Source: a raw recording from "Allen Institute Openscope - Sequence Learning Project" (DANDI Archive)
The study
Head-fixed mice on a running wheel passively watch three 2 s greyscale natural movie clips (A, B, C) while a multi-plane two-photon microscope images four visual cortical areas at two depths each. Random-order sessions come before and after training sessions, in which A-B-C is repeated for 50 min, then shown in random order for 20 min.

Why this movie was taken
It is one of many recordings collected to compare activity across areas and training; nobody chose it for what it shows. Awake male mouse 690567 (141 days, Cux2-CreERT2;Camk2a-tTA;Ai93), no earlier A-B-C training on record, 35 min into the session, repeats 351-361 of 500. Lateromedial visual cortex (LM), 265 µm deep. GCaMP6f in upper-layer excitatory neurons brightens when a cell fires. Left: fluorescence, fixed contrast. Right: the same field as dF/F against each pixel's median in this clip, 0% (black) to +59% (white); only increases show, and flickering speckle is noise. 142 frames over 59.32 s (about 0.42 s apart), each averaging 4 raw frames, so brief events are blurred; smoothed, motion-corrected by the authors. Pixels 1.19 µm. Clips run back to back: A starts at 0.8 s, B at 2.8 s, C at 4.8 s, repeating every 6 s. Recorded running speed is 0 throughout.

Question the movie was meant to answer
Which cells, if any, change brightness while the sequence repeats, when, and does any change recur with a particular clip?

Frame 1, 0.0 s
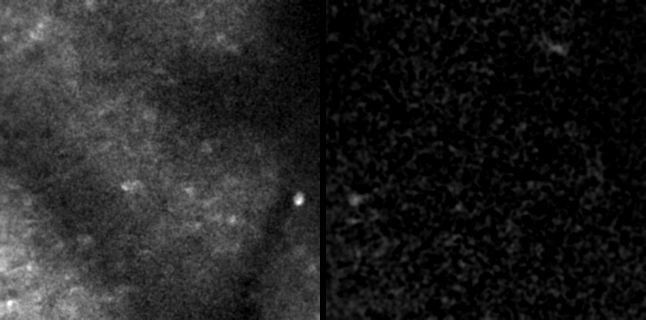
The tissue is upper-layer cortex in LM, a higher visual area that receives input from primary visual cortex. Its excitatory neurons carry GCaMP6f: spikes open voltage-gated calcium channels, calcium binds the sensor, and fluorescence rises quickly, then fades over some hundreds of milliseconds as calcium is cleared. Labelled dendrites and axons between the cell bodies add a diffuse neuropil glow. The broad dark bands crossing that glow are probably blood vessels, or the shadows of vessels lying above this plane.

The repeating A-B-C sequence asks whether particular cells fire at a fixed point in each 6 s cycle. The mouse is stationary, so running should not add its usual boost to visual cortical activity.

The population is mostly quiet now, in the last 0.8 s of a C clip. Only two small patches stand slightly above their own medians, one in the upper tissue near the dark margin and one at the edge opposite the brightest spot; either could be a weak or decaying calcium transient. The brightest compact spot, beside a dark band, shows no dF/F increase, so its brightness is close to its usual level and says nothing about firing now. The close-up region holds only noise-like speckle. One frame cannot link either patch to clip C.

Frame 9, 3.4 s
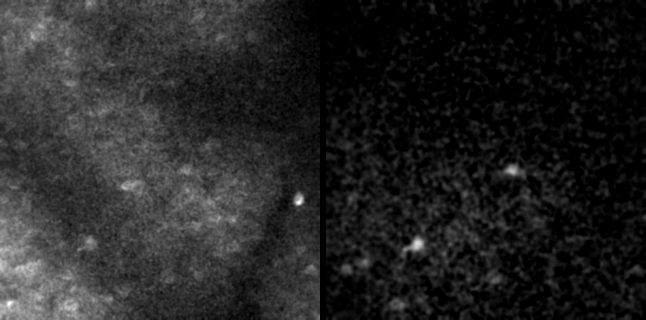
Different small sets of LM neurons fire as clip A gives way to B. The two weak patches from the end of C fade early on. As A begins, a cell within the dark band at the field edge brightens by about 40% and decays over roughly a second; it could be an onset response, but one pass cannot show that. About 0.5 s into A, a ring-shaped soma brightens and is nearly back to baseline by the next sample. The ring fits GCaMP6f filling the cytoplasm but not the nucleus. Later in A, a cell in the brighter tissue beyond the dark band rises to the strongest signal so far, with a thin process attached, probably a dendrite; only a trace remains just after B begins.

Now, 0.6 s into B, two other cells lead. One beside the dark band was already rising at B onset, and a short process, probably a proximal dendrite, is lit with it. The other has appeared within the last sample. Diffuse signal has also risen around them, probably shared neuropil activity. One pass cannot separate clip responses from spontaneous firing.

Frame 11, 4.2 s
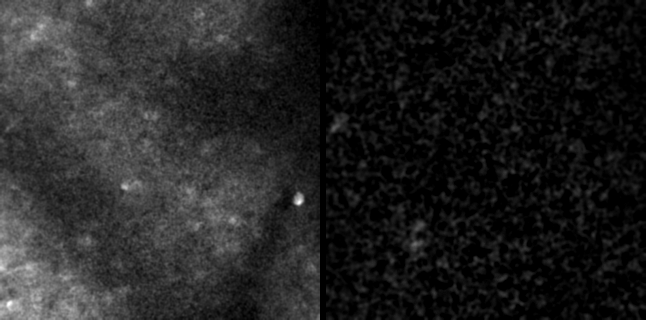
LM's activity swells slightly in the middle of clip B, then nearly stops. The two leading cells stay lit at 1.0 s into B. The one beside the dark band remains strong in its soma after its process has faded, perhaps because calcium clears faster from a thin dendrite with a high surface-to-volume ratio. The other cell is a little dimmer. A cell in the bright tissue beyond the band strengthens, a compact spot within the band appears, and a fuzzier patch at the tissue edge joins them. The diffuse glow is also highest at this moment, about 4% above its median across the field.

By 1.4 s into B, almost all of these cellular signals have dropped within one sample, leaving faint traces at the band-side cell, just beside it and at the edge, and the diffuse glow has fallen by about half of its rise. GCaMP6f's fast decay after a shared pause in firing could explain this. Resting cells keep their usual appearance, so a change of focal depth is an unlikely cause. Later B clips will test whether this sequence recurs.

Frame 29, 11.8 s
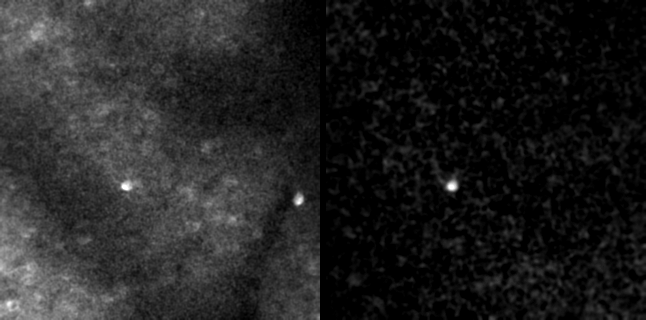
One LM neuron dominates the end of this interval, firing strongly in the second B clip. It is silent 0.5 s into B, exceeds the dF/F ceiling from 1.3 s, and is slightly smaller but still bright 1.0 s into C. GCaMP6f usually fades faster than that, so firing probably continued or resumed. Thin extensions from the spot, probably proximal dendrites, support a real transient. It was lit before C began, so C onset cannot have triggered it.

A small neuron near the upper dark margin leads it, already bright 0.9 s into B, and has faded by the start of C. A cell in the upper tissue joins them at 1.3 s; it sits where an elongated patch brightened from late in the first C into early A, so it is not tied to one clip.

Before this, the band-side cell of the first B proves not to have stopped. It returns almost to the ceiling 1.8 s into that clip, stays strong at C onset and flickers again late in C. The field is then nearly silent from mid-A to early B.

Neither leader of the first B pass is active at the same phase of the second, and the dominant cell was only faint around the first B–C transition. So far this favours variable or spontaneous firing over reliable clip responses.

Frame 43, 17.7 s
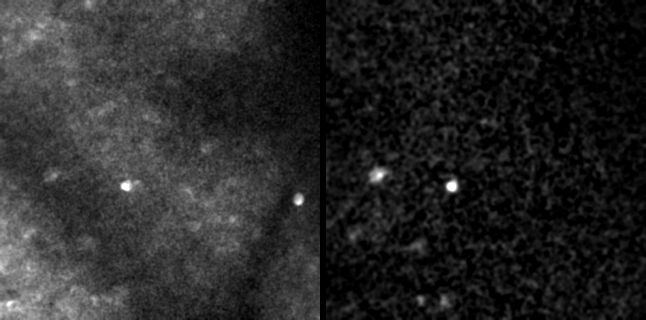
Two LM neurons repeat their firing at nearly the same point of clip B, making them the first candidates for a clip-linked response. The dominant neuron's calcium signal decays to a weak remnant by late C and is gone through A. It reappears 0.8 s into B, exceeds the dF/F ceiling by 1.2 s, with thin dendrites lit at that moment, and is still saturated 0.9 s into C, so it is probably firing repeatedly. The small neuron near the upper dark margin is bright 0.8 to 1.2 s into B and nearly gone by C, as on the previous pass, so it follows B more tightly. Both may prefer something near the middle of B. This weakens my earlier lean toward spontaneous firing, but neither had a comparable event on the first pass, and two matches could be chance.

Other cells fire sparsely. One in the bright tissue beyond the dark band is active late in C, and the ring-shaped soma that fired early in the first A fires again 0.2 s into this A. Now a cell within the band joins the dominant one, with fainter, fuzzier patches nearby that may be out-of-focus cells or neuropil.

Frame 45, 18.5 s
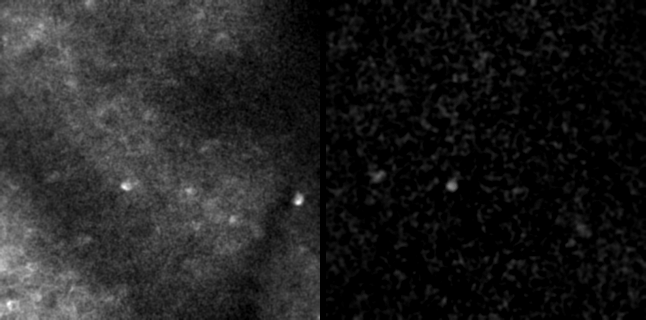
The dominant LM neuron winds down in the second half of clip C, as it did on the previous pass, so the end of its response now repeats as well as its rise. Its signal falls from saturation to moderate at 1.3 s into C and weak at 1.7 s, the stepwise decline expected as firing slows or stops and calcium is pumped out. The cell within the band fades in parallel, but two cells declining together need not be connected; both may simply have lost a shared drive.

Meanwhile a cell in the bright tissue beyond the band, only faintly lit before, fires briefly: it is strong at 1.3 s into C and gone one sample later. It lies about 45 µm from the cell active late in the previous C, so this is a different neuron and not a recurrence. A single short burst can end that quickly with GCaMP6f, though the surrounding glow and resting texture also change, so a slight focal shift may have exaggerated the loss. The field is nearly quiet just before A.

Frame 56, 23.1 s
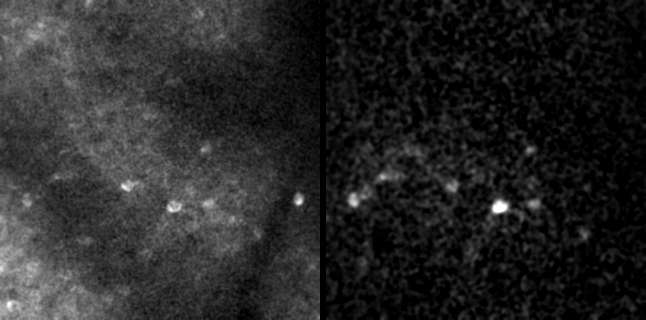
LM's activity shifts to other neurons, and the earlier dominant cell has not yet repeated its strong event, which weakens the case for its clip response. Its remnant fades early in A. Late in A, a spot just beside it, probably a neighbouring cell, lights instead. The former leader reappears 0.7 to 1.1 s into B, as before, but is dark at 1.5 s, when it was saturated on the last two passes, and only weak 0.3 s into C.

The small neuron near the upper dark margin, by contrast, fires 1.1 s into B for a third successive B clip, though more weakly. Two thin processes at the field edge, dendrites or axons probably belonging to one unseen neuron, light at the same moment. A cell in the bright tissue beyond the band saturates at 0.7 s into B and is down to a modest signal 0.8 s later, as expected of a brief burst; it was also active at this phase of the first B, and late in the second C.

Now one soma leads, with several weaker cells and diffuse neuropil, suggesting shared drive. Signal near the in-band cell also returns, as it did in the previous C. However, the resting texture changes here more than at any other time, so a focal shift may contribute.

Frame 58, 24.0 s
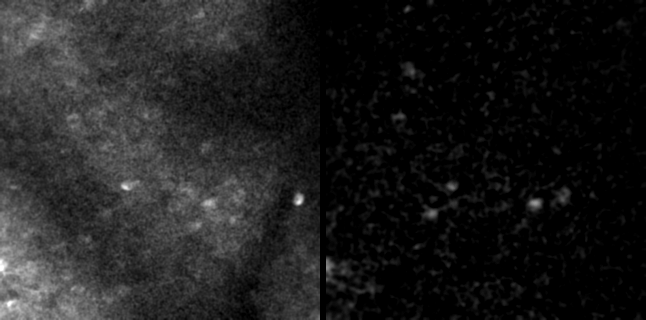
LM's activity passes from one small set of neurons to another during early and mid C, and the dominant neuron proves to be among them. It rises to a strong signal 0.8 s into C, then falls back by 1.2 s. On this pass its activity therefore comes in two parts, a weak one in mid B and a stronger one in early C, so it did not fail to respond but its timing varied.

The soma that led 0.3 s into C has dropped by 0.8 s and is silent by 1.2 s, as expected after a brief burst. A cell near it, only moderately active at first, peaks at 0.8 s and then fades to a moderate signal. Sequential peaks in neighbours do not show that one excites the other; they may have different clip preferences or be firing spontaneously.

The patches in and around the dark band vanish within one sample, so the possible C-linked signal there is short on this pass. By 1.2 s a new weak spot appears near the band, with fuzzier signal in the bright tissue at the field's edge. Diffuse neuropil signal falls at the same time, consistent with less shared activity, though the resting texture is also recovering from its change one sample earlier, so a focal shift could add to this turnover.

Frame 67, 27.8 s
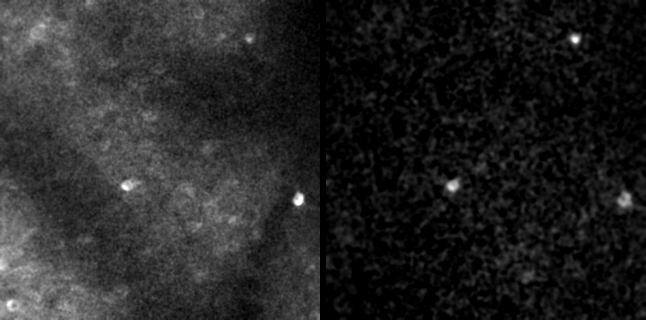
Activity in LM now passes through three groups of neurons. A cell in the bright tissue beyond the band, cut by the field edge, saturates 1.6 s into C and stays bright until about 1.3 s into A, then fades. GCaMP6f decays faster than that, so the cell probably fires repeatedly, and A cannot have triggered a response that began in C.

Late in A, several upper-tissue neurons fire close together. One leads at 1.3 s and fades as its neighbour, weakly active at the end of C, rises and continues into B. This may reflect shared drive or similar clip preference, but nothing shows one exciting the other. All are silent 1.0 s into B.

By then three others are active. The neuron near the upper dark margin fires for a fourth successive B, again about 1 s into the clip, and strongly. The dominant neuron beside the broad band fires with it, also for the fourth B in a row, which strengthens its clip-linked case; the cell lit here in the very first B was another neuron, about 80 µm away. The brightest resting neuron also rises, which it has not done in earlier B clips.

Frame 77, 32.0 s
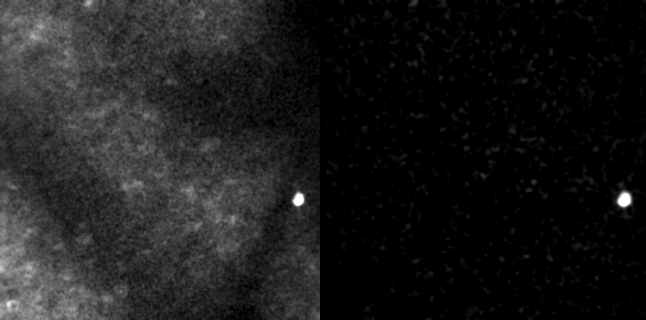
The brightest resting neuron fires strongly enough in C to light its dendrites, probably through spikes travelling back from the soma and opening dendritic calcium channels. It is weak through late B and early C, exceeds the dF/F ceiling by 0.6 s into C, and is strongest at 1.1 s with branching processes lit. The dendrites are dark again by the end of C, but the soma stays saturated to 1.2 s into A. Continued firing is likely, though abundant indicator could buffer calcium and slow its decay. A did not trigger this event.

The dominant neuron peaks at and above the ceiling late in B and fades through C, repeating its earlier shape, while the upper-margin neuron fades before B ends. The ring-shaped soma that fired early in two A clips now fires at C onset with faint processes lit, so it is not selective for A.

A cell within the band is bright 1.1 s into C. It lies about 80 µm from the in-band cell of the two previous C clips, so in-band signals there do not come from one neuron and give little support for a C-linked response. The rest of the field is now nearly silent, so the lasting signal belongs to one neuron and is not shared drive.

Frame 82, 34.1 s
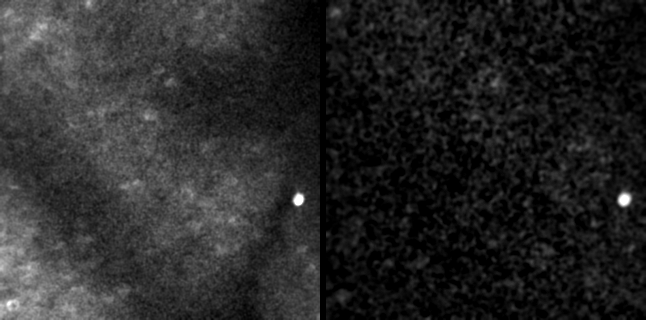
One LM neuron carries nearly all of the strong activity here, and it probably fires again as clip B begins. The brightest resting neuron dips just below the dF/F ceiling at B onset, then climbs again, peaking 0.9 s into B, and is still very bright at 1.3 s. Slow clearance or calcium buffering alone could stretch a decay but not reverse it, and the rise is far larger than the few per cent by which the surrounding glow changes, so this favours renewed spiking. The signal has now spanned C, all of A and most of B, whereas the cell was only weak late in the previous B. That looks more like a prolonged bout, spontaneous or state-driven, than tuning to one clip.

The neurons that fired in the previous four B clips both stay silent in this one. Neither the dominant neuron nor the upper-margin neuron shows any rise up to 1.3 s into B, a clear miss in an otherwise repeating pattern. By then weak diffuse signal has risen across the field, so the neuropil still responds or fluctuates while these cells do not. A dim patch in the upper tissue lies more than 100 µm from the upper-margin neuron and is not a repeat of it.

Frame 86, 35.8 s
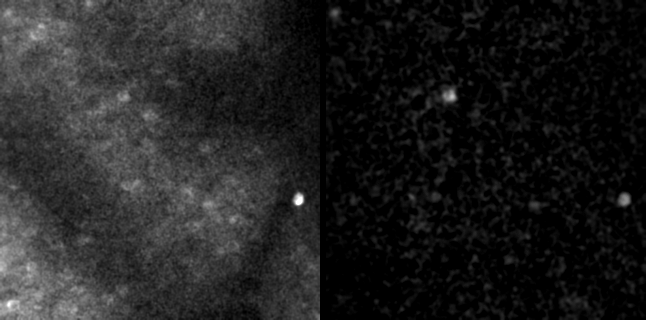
The prolonged bout in the brightest resting neuron is winding down as other LM neurons fire briefly around the B–C change. Its signal falls from near saturation late in B to moderate at C onset, then lingers 1.0 s into C, so some firing may continue or its calcium may clear slowly. It was already declining before C onset, so C did not end the bout. The dominant and upper-margin neurons let the whole B clip pass without firing.

At 0.1 s into C, a corner cell in the upper tissue, previously faint, saturates, then decays over two samples as expected after a short burst. A cell in the bright tissue beyond the band lights with short processes, probably dendrites, and is gone by 1.0 s. It is far from the ring-shaped soma active at the previous C onset, so this is not a recurrence.

In-band signal appears before C and vanishes by 0.5 s, further weakening the C-linked reading, since C cannot have triggered it. By 1.0 s another upper-tissue soma fires, while diffuse neuropil stays low, so this is sparse firing rather than a shared surge.

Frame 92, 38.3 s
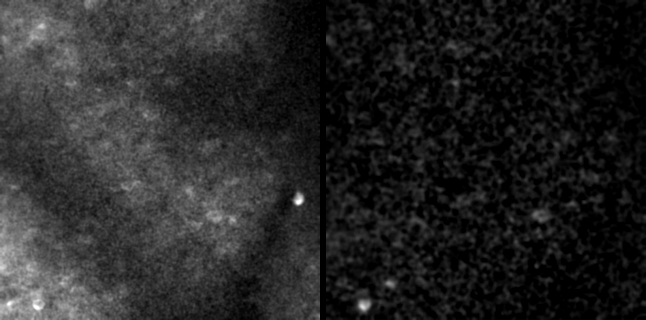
The long bout in the brightest resting neuron ends, and LM returns to short, scattered firing. Its calcium signal declines steadily through late C and is near rest 0.6 s into A, about 8 s after it first saturated. An early-to-mid C surge launched that bout; at the same phase of this C the signal was only falling, which argues against reliable C tuning. The slow tail suggests firing that tapers off, or slow calcium clearance.

Other neurons take brief turns. The upper-tissue soma fades by late C, as weaker spots beside it and near the dark margin come and go. Early in A, the in-band cell at the field edge that fired at the first A onset lights weakly again, 0.2 s into the clip, followed by another cell beside the band; one near the narrow dark band follows at 1.1 s. Now, 1.5 s into A, a ring-shaped soma beyond the band lights with a smaller neighbour. The cell that led late in the first A was about 80 µm away, so this is a different neuron. Weak diffuse signal has risen too, perhaps shared neuropil activity.

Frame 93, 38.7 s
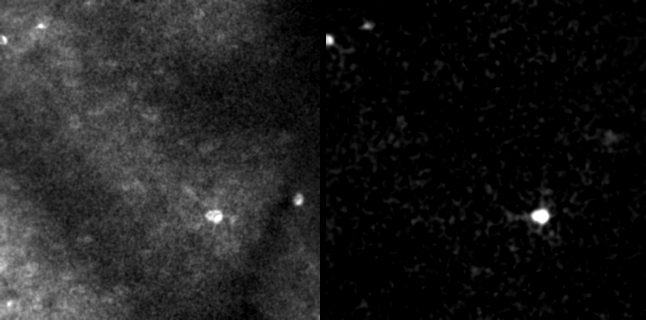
One LM neuron fires strongly at the very end of clip A. Its soma, only a faint ring one sample ago, now exceeds the dF/F ceiling. Faint extensions, probably proximal dendrites carrying back-propagated calcium signal, leave the soma. The rise began before B, so B onset cannot have started it; late A is the likelier visual drive, though spontaneous firing remains possible. No strong event was noted here at earlier A–B changes, so this pass alone does not show a clip response.

An upper-tissue cell cut by the field edge also brightens sharply. It lies about 30 µm from the corner cell that fired at the previous C onset, so it is another neuron. A weaker spot nearby matches a cell that fired at the A–B change two cycles earlier, a tentative recurrence. Meanwhile the ring-shaped soma beyond the band and its neighbour go dark within one sample, as expected after a brief burst. Diffuse neuropil signal falls, so the leader's surge is not part of a field-wide rise.

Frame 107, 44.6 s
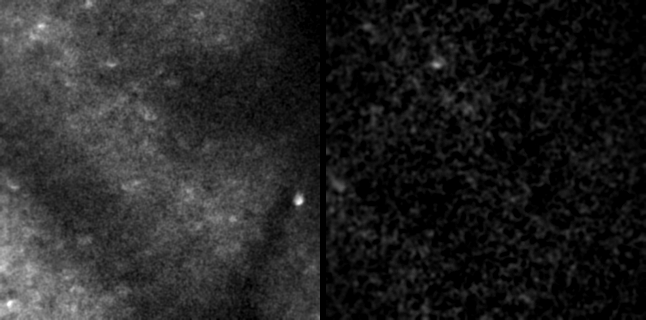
LM's late-A leader does not repeat, so its strong event now looks more like spontaneous or variable firing than a reliable clip response. Its calcium signal is weak 0.7 s into B, and its soma shows no clear signal now, 1.8 s into the next A, near the phase of the earlier peak.

In B, the upper-margin neuron fires again, 0.7 to 1.6 s into the clip, at about half its best strength, so it resumes after missing one B. The dominant neuron stays silent for a second successive B, which separates the two cells' behaviour. A soma near the former leader and a cell beyond the band light with processes attached, probably dendrites; the first process runs toward the leader, but this does not establish a synapse. At 1.2 s into B the same two thin edge processes that lit in an earlier B light again.

The field then stays sparse through C, with a corner cell beyond the band active at 1.3 s. In A, the in-band cell at the field edge saturates at 1.0 s, as two others brighten, and leaves only a trace 0.8 s later. This is the cell that fired at the start of the first A and, weakly, early in the previous A; it has been active in several A clips but at differing times. Diffuse upper-tissue signal is now slightly raised, perhaps from weak neuropil activity.

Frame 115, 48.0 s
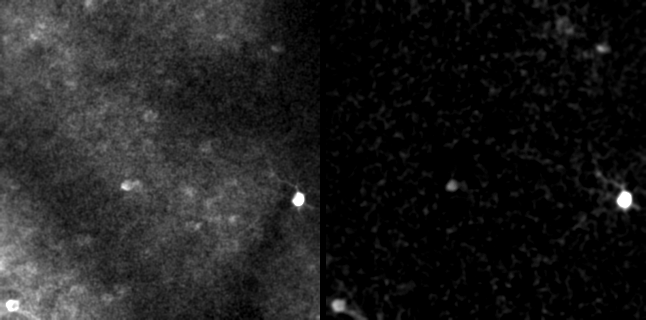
The two B-linked LM neurons fire together again, then the brightest resting neuron begins another strong bout in C. At 1.1 s into B, the dominant neuron beside the broad band and the upper-margin neuron are both bright. The dominant neuron had missed two B clips and the margin neuron one of those, so each responds to B on most passes but not all. The margin neuron fades by the end of B. The dominant neuron drops sharply at the end of B, then partly recovers in C, suggesting renewed firing. Two cells beyond the band light briefly late in B.

The brightest neuron is at rest late in B, saturates 0.7 s into C and is stronger at 1.2 s, with branching dendrites lit. Its previous bout surged at a similar C phase, so my doubt about C tuning needs softening; still, intervening C clips evoked no such surge. The corner cell beyond the band that fired 1.3 s into the previous C fires at 1.2 s of this one, with a process lit, probably a dendrite; two matches make only a tentative C link. Diffuse neuropil stays low, arguing against a field-wide surge.

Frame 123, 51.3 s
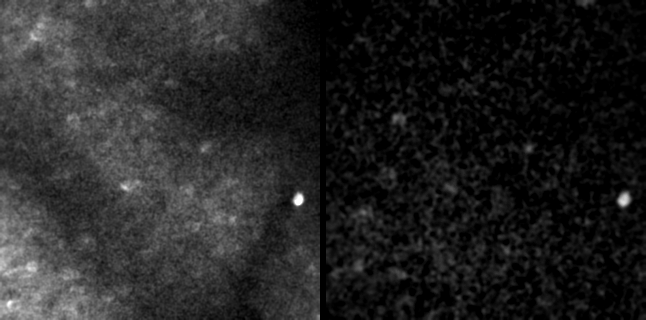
The brightest LM neuron's second bout surges again as C ends, carries through clip A and weakens as B begins. Its dendrites and soma dim 1.6 s into C, then the soma jumps to its strongest level around the C–A change with its dendrites lit most extensively. A burst on top of the bout explains both together better than slow clearance does. The dendrites are mostly dark by 0.7 s into A while the soma stays near or above the ceiling almost to the end of A, dropping below it by 0.5 s into B. The earlier bout re-saturated at this phase, so the two share a C start but not a fixed course; firing that tapers off, with slow calcium clearance, fits better than a response locked to A or B. A fuzzy patch joined to it early in A may be a dendrite or a neighbouring cell.

Meanwhile the corner cell goes dark between late C and early A. The ring-shaped soma fires 0.4 s into A with a faint process and is nearly gone one sample later. By position it is the cell that fired early in the first and third A clips and weakly in the sixth, but it also fired at one C onset and missed other A clips, so its A preference is tentative. By early B only weak spots and slight diffuse signal are present, including faint signal at the dominant neuron.

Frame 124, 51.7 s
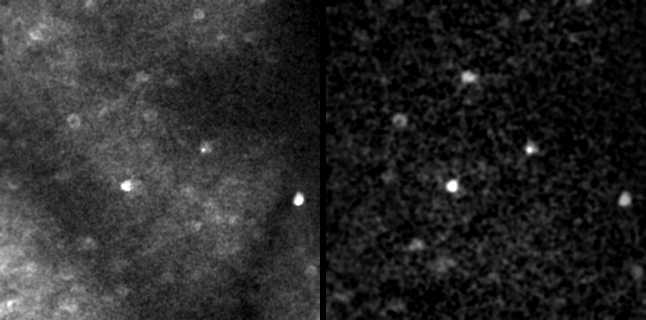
The dominant LM neuron fires again in clip B, which adds to the case for a recurring B response. It goes from a faint trace 0.5 s into B to beyond the dF/F ceiling at 0.9 s, within the range of onsets it showed on earlier passes. The upper-margin neuron, its usual partner, has only a weak signal so far.

A different compact neuron, just below the dark upper region, rises sharply at the same time. It is about 140 µm from the upper-margin neuron and overlaps the ring-shaped soma that fired early in A, but its signal is centred about 10 µm to one side, so it is probably a separate cell. It showed no clear activity in earlier B clips, so it is a new participant and not a recurrence. Shared drive early in B would explain the joint timing without any connection between the two.

A patch and a ring-shaped soma in the upper tissue also appear, while the brightest neuron keeps declining as its bout tapers off. Diffuse signal rises across the field to about 4% above its median, so some of this is a broader increase in activity.

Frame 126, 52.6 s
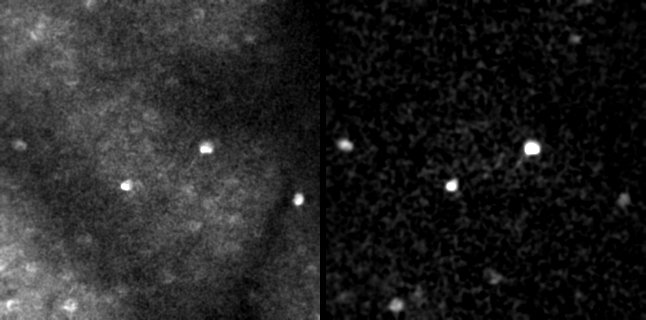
The two strongest LM neurons stay active almost to the end of clip B, but with different time courses, so each probably follows its own drive and is not copying the other. The dominant neuron is still above the dF/F ceiling 1.8 s into B, its bright area slightly smaller. The compact neuron below the dark upper region keeps climbing until it saturates and lights a thin process, probably a dendrite; this is its first strong event, so only the dominant neuron adds to the evidence for recurrence. The upper-margin neuron, which has fired on most earlier B clips, is active too, but only modestly at 1.4 and 1.8 s.

A cell at the field edge, where the broad band begins, saturates 1.4 s into B and then dims, as expected of a brief burst. One beyond the band lights late in B. The brightest resting neuron's bout is almost over. The weak ring-shaped soma and upper-tissue patch have gone, and the diffuse signal has fallen from its peak, so the broader rise was brief and centred on mid B.

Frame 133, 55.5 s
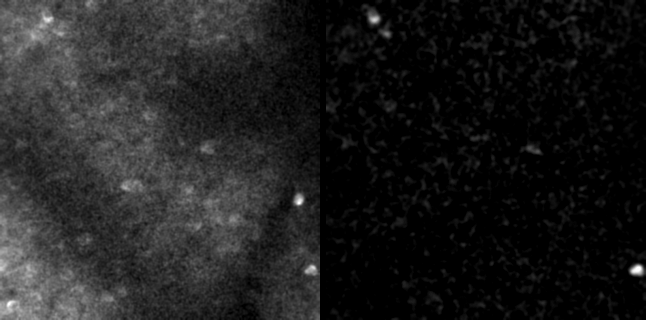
The dominant LM neuron and the compact neuron below the dark upper region wind down through clip C, the dominant one first. It drops below the dF/F ceiling by 0.2 s into C and is gone by 1.9 s. The compact neuron is still at the ceiling at 1.1 s and leaves only a trace 0.7 s into A, so it probably kept firing through much of C. Their different decays again fit separate drives.

The upper-margin neuron now behaves differently from earlier passes. After a weak response in B it fires its strongest burst 0.6 s into C and is nearly quiet half a second later. It had fired mainly in mid B until now, so this is a clear exception to its B preference.

An upper-tissue soma fires with it at 0.6 s into C. The same soma, by position, fires again early in A with a neighbour, arguing against selectivity for either clip. The brightest resting neuron shows no surge in this C, further weakening its C-linked case. A cell at the tissue edge, beyond the narrow dark band, is weak 0.3 s into A and near the ceiling by 0.7 s. A's onset could have driven it, but one pass cannot exclude spontaneous firing.

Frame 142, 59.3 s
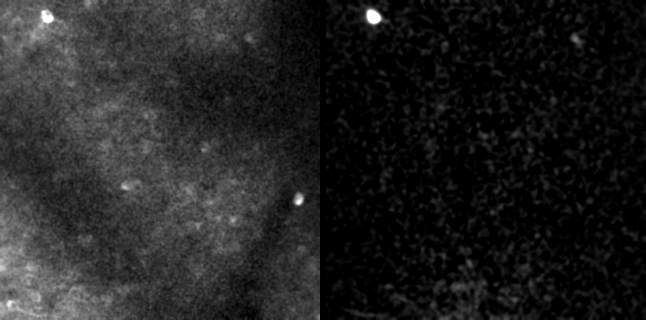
LM ends the recording with its two B-linked neurons active again. Both look quiet 0.4 s into B. The upper-margin neuron rises from 0.8 s, peaks at 1.3 s and fades into C; the dominant neuron shows a smaller rise at the same time, well short of its earlier saturation. The upper-margin neuron has now fired in eight of ten B clips, usually about 1 s in, and the dominant neuron clearly in seven. They are the best clip-linked candidates, with variable strength.

The two thin edge processes beyond the band, dendrites or axons, also light 1.3 to 1.7 s into B. They lit at nearly this phase in two earlier B clips and together each time, so they probably belong to one neuron that responds to B on some passes.

The edge cell's burst dies away by late A. The upper-tissue soma that fired early in A also fires 0.8 s into B, is faint at C onset and exceeds the dF/F ceiling 0.5 s into C. It fired 0.6 s into the previous C too, but with activity in all three clips it is not selective. The brightest resting neuron shows no bout in this C either, so its bouts were probably spontaneous.

